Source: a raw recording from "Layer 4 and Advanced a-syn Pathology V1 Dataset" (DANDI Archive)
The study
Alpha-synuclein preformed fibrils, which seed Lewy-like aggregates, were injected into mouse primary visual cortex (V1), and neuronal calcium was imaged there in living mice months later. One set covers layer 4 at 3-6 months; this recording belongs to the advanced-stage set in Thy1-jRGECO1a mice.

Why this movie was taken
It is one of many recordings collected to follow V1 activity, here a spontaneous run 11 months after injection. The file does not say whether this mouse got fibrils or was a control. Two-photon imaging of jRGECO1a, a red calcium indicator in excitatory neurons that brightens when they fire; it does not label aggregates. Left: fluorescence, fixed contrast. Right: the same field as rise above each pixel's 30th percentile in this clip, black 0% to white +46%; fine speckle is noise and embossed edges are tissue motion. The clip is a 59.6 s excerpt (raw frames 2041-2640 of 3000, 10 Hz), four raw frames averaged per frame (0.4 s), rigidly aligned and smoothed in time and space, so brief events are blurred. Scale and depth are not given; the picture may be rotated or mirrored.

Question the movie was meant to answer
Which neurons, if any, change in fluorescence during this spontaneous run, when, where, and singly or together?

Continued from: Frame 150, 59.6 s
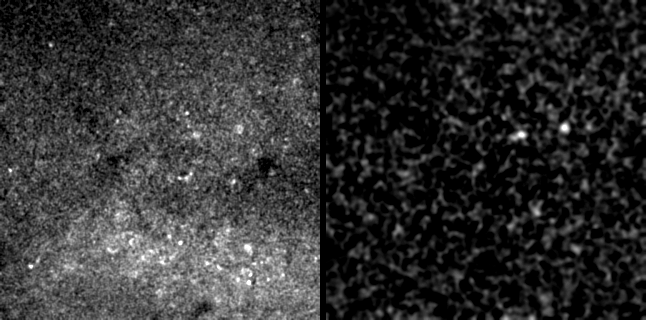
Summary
Excitatory neurons in V1 load calcium when they spike and clear it afterwards, so jRGECO1a reports short spike trains in somata and pooled activity in the surrounding dendrites and axons. The network starts quiet (0.0 s), then neuropil calcium rises broadly by 2.4 s. Individual neurons follow in loose succession, and three bright-zone cells overlap at 5.6-6.4 s. The field stays raised until a further rise at 8.8 s, then runs down to its minimum at 12.0 s.

Several cells fire together around 13.2 s, and mostly sparse firing then moves between cells, with broad rises again at 29-32 s. Two neurons between the vessel gaps overlap at 31.6-32.0 s. The clearest joint event comes at 38.0 s, when about seven sources brighten together; it is gone by 38.8 s. Selective firing then resumes, with strong field-wide rises at 47.6, 51.2 and 54.8 s (the largest, about 7%) and a smaller one at 57.6 s. Shared synaptic drive or arousal probably produces these rises. Fine structure keeps its sharpness within about 3% throughout, so field-wide focal drift is not a likely cause.

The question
The movie answers this largely. About 45 compact sites brighten, mostly singly or in twos and threes, usually for 0.4-1.2 s, in both the bright zone and the dim neuropil, and more than half do so more than once. One dim-region soma fires around 3, 13, 38, 44, 49, 52 and 58 s, and the compact bright-zone body around 3.6-7.6, 16, 20, 35 and 58 s. Near-solitary firing is clearest at 12.4 and 48.8-49.2 s, overlapping pairs or trios at 5.6, 20.0, 31.6-32.0 and 59.6 s, and joint recruitment at 38.0 s. Near-quiet frames (0.0, 12.0 and 53.2 s) show local signals do not persist. Most visible ring-shaped somata stay flat at any moment.

The number of active sites follows the neuropil level (correlation about 0.6). Yet even the 38.0 s group is no larger than independently time-shuffled sites sometimes give, so fixed ensembles are not shown. Weak spots and exact membership remain uncertain because of noise and 0.4 s averaging, which sets much of the visible duration of brief events. Fibril-seeded mice had raised spontaneous activity in somatosensory cortex in other work (PMC8643497), but nothing here identifies treatment or a pathological effect.

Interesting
1. Recruitment varies between bouts. The recurrent dim-region soma fires almost alone at 48.8-49.2 s, beside one other cell at 44.0 s and within a larger group at 38.0 s, and cells paired at 20.0 s return separately. Membership seems flexible rather than fixed. Confidence is moderate; cell traces from the full recording, against time-shuffled data, would test it.

2. Diffuse rises can favour one region: the dim neuropil at 7.6, 13.2, 21.6, 40.0 and 50.4 s, the bright zone at 20.0, 29.2 and 55.2 s. The bias holds in absolute signal as well as fractional change, and active sites in each region follow their own neuropil more than the other's, suggesting region-specific input. Confidence is moderate, because slight tissue tilt could mimic part of it. A calcium-independent reference label and simultaneous pupil and running measurements would help.

3. Some small puncta stay bright without a matching rise and are probably lysosomal indicator, which co-localises with LAMP-1 in other V1 tissue (PMC4846379), or lipofuscin. Others prove active, such as the larger compact body. Confidence about their identity is low. Spectral imaging, and histology for lysosomes and phosphorylated alpha-synuclein in the same cells, would separate the possibilities.

